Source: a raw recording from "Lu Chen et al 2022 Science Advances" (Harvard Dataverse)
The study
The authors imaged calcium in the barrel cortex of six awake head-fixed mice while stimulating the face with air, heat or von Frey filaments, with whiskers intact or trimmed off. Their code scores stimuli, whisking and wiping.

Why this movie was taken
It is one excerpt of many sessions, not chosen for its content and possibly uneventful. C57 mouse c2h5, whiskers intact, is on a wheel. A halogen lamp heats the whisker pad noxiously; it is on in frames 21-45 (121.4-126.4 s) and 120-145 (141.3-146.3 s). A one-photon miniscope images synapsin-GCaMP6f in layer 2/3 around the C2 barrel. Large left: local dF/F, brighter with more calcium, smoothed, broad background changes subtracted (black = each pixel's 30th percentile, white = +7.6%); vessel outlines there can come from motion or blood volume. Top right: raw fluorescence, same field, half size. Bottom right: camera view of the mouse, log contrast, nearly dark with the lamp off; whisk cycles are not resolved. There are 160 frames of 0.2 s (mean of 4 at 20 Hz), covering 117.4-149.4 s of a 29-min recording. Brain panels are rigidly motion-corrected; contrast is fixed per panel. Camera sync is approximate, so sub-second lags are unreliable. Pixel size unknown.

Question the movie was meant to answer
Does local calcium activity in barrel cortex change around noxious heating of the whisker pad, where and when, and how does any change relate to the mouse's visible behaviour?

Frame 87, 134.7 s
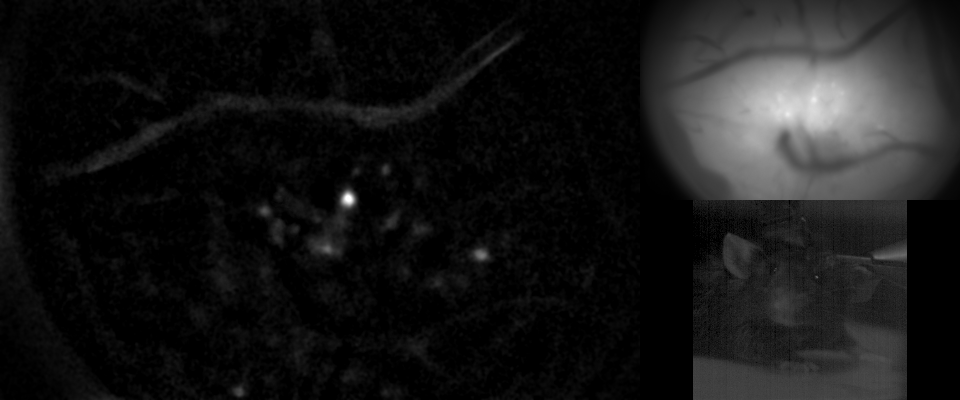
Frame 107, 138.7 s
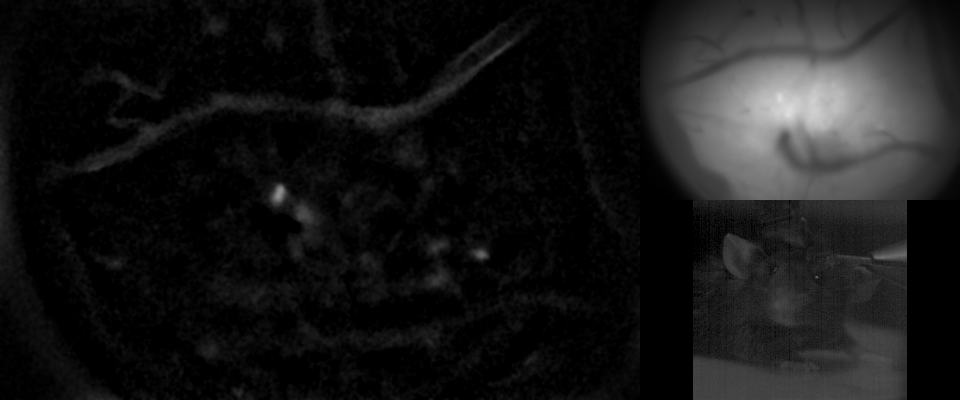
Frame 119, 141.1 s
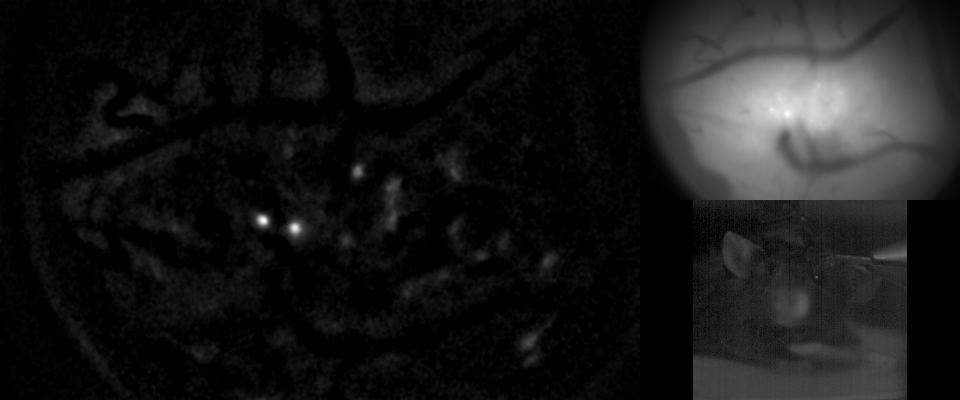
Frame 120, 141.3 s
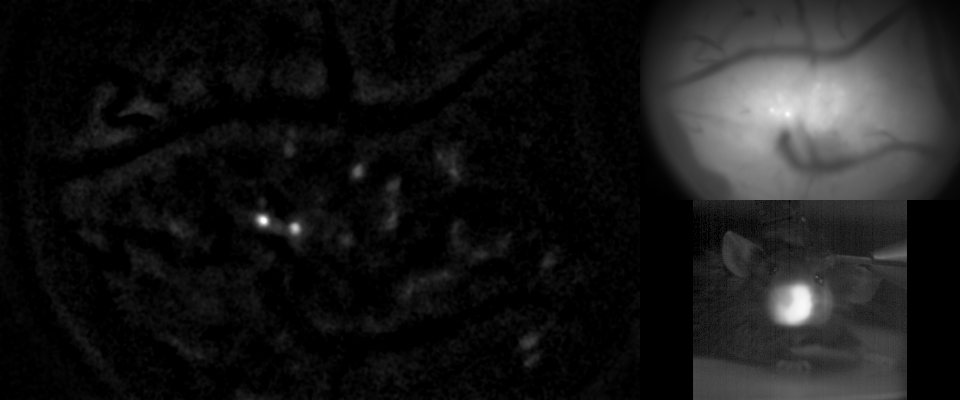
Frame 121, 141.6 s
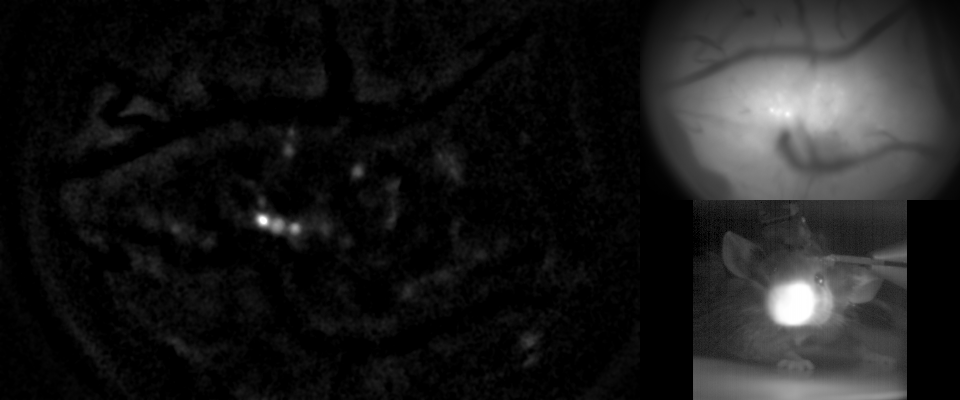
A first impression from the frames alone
The strongest 'heat while still' cells seem to be the same cells that fire during unheated rest. Seen by eye: the cell that reaches the display ceiling at about 145.4 s, in the still, heated mouse, lies where the dominant source of unheated rest lay at 132.7-135.5 s. The cell above the row that flares at about 143 s overlies a source active through much of 130-139 s. The string that brightens near 144 s, led by one compact cell, matches the string already active at 117.4 s, before any heating. Inference: much of the best candidate heat response may be a quiescence-linked ensemble returning once the mouse stops moving, with heat perhaps adding gain. The notes treat the late recruitment as the best heat candidate without making this comparison.

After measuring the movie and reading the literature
Heated-still cells also fired during unheated rest
In this one clip, 9 of 13 touch-cortex cells that preferred rest also fired while the mouse sat nearly still under a hot lamp (against 4 of 29 that preferred movement), but the match was absent in all four other recordings where it could be tested.

First, what failed. The match did not repeat in any of four testable movies, and the decisive test, aligning the full 29 minutes to every stop with and without the lamp, cannot be run on a 32-s excerpt. Stopping as the cause is therefore inferred from one bout.

What is seen in this clip is solid. The long-bright source, the one above the row and the lead of the central string lie at the same place, with footprints correlating at 0.96-0.99, in unheated rest and under the lamp. Of 13 sources that prefer rest, 9 fired in the heated quiet bout, against 4 of 29 that prefer movement (p=0.0007). The pattern matched rest at r=0.54 and movement at -0.14 to -0.32. Cell excitability alone does not explain it (p=0.0003), and of 160 time placements only the true one and its neighbour reach it.

But the heated bout was not pure stillness. Whiskers and ears moved for about a second after the paws stopped, when movement-preferring sources contributed, and a small movement at frames 133-136 preceded the long source's largest rise. Four of the ten strongest heated sources prefer movement. The string was already decaying at frame 1 and its lead also rises near lamp onset; its lower source is mixed (0.65).

Does heat add to rest? Group means suggest so (21.3 against 15.6), but only 10 of 13 sources follow, p=0.15. Not established.

A stable quiescence ensemble is also doubtful. The opening rest matches neither later rest (0.09) nor heat (0.00); halves of the long rest agree at 0.33. In the same mouse's trimmed session, in the same field, these sources were not selective for rest or heated stillness, and heated patterns were unrelated (0.03), though rest patterns correlated weakly (0.31). In five heated-still bouts of three movies, rest-preferring sources were not significantly favoured.

Could processing make the match? Averaging four frames and smoothing blur timing and merge neighbours, and one-photon imaging stacks cells from different depths, so 'source' may not always mean one cell. Clipping at zero and 255 limits amplitude comparison. None easily creates identical footprints at separate times, and the long rise is in the raw panel. Excerpting is the larger risk: one bout was available.

The nearest paper opened, PMC6565743, already describes rest cells in barrel cortex layer 2/3; PMC9243138 reports weak heat drive there. What remains new is one clip's overlap, useful as a caution: late recruitment under the lamp needs a rest control.

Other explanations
1. Coincidental or slow session-state recurrence of a group of cells, unrelated to stopping; about 30%. For: 0 of 4 repeats, one bout, poor rest-to-rest agreement. Against: individual excitability is rejected as the sole cause (p=0.0003), and the match is time-specific (2 of 160).
2. Heat response in cells that are also spontaneously active; about 12%. For: 10 of 13 rest-preferring sources higher than in matched rest; (278,239) and (406,225) nearly silent in rest. Against: p=0.15; first, moving heat trial recruits other cells (r=-0.21); trimmed-session heat pattern unrelated (0.03).
3. Small face or whisker movements common to rest and heat; about 5%. Seen under the lamp; untestable in the dark.
4. Artefact (mixing of overlapping cells, clipping, baseline, registration); about 3% for the long source, above source and string lead, a real concern for the lower string source.

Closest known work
Nearest: PMC6565743 (opened, passages read): L2/3 and L5 calcium in barrel cortex during running, whisking and touch; some neurons decrease with running and rare 'Rest cells' are most active when stationary without touch. Same: rest-active L2/3 cells. Left as new: their overlap with activity under noxious heat, in one clip.
PMC9243138 (opened, passages read): noxious heat to the whisker pad did not raise barrel-field L2/3 multiunit activity and only a few single L2/3 neurons responded. Consistent with weak heat drive; no rest comparison.
PMC8376248 (search abstract only, not opened): spontaneous and evoked activity of the same L2/3 visual cortex neurons, with fewer than half active in both of any two sessions. Similar lability, different area and stimulus.

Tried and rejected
Whole-panel camera motion: light flashes in the dark (e.g. frames 72, 92) raise motion in every camera box, so isolated spikes were not counted as movement. Seeds 7 px apart double-counted cells; 15 px spacing gave the same result. Rise threshold 8-18: r 0.48-0.54. My earlier statement that stillness is strict from frame 130 was wrong: movement returns at 133-136. A heat gain read from group means was withdrawn after the per-source test. A stable heat pattern across the two lamp trials was not found (r=-0.21). Cross-session matching by rigid shift (raw panel r=0.94) may blur small offsets and lower those values.

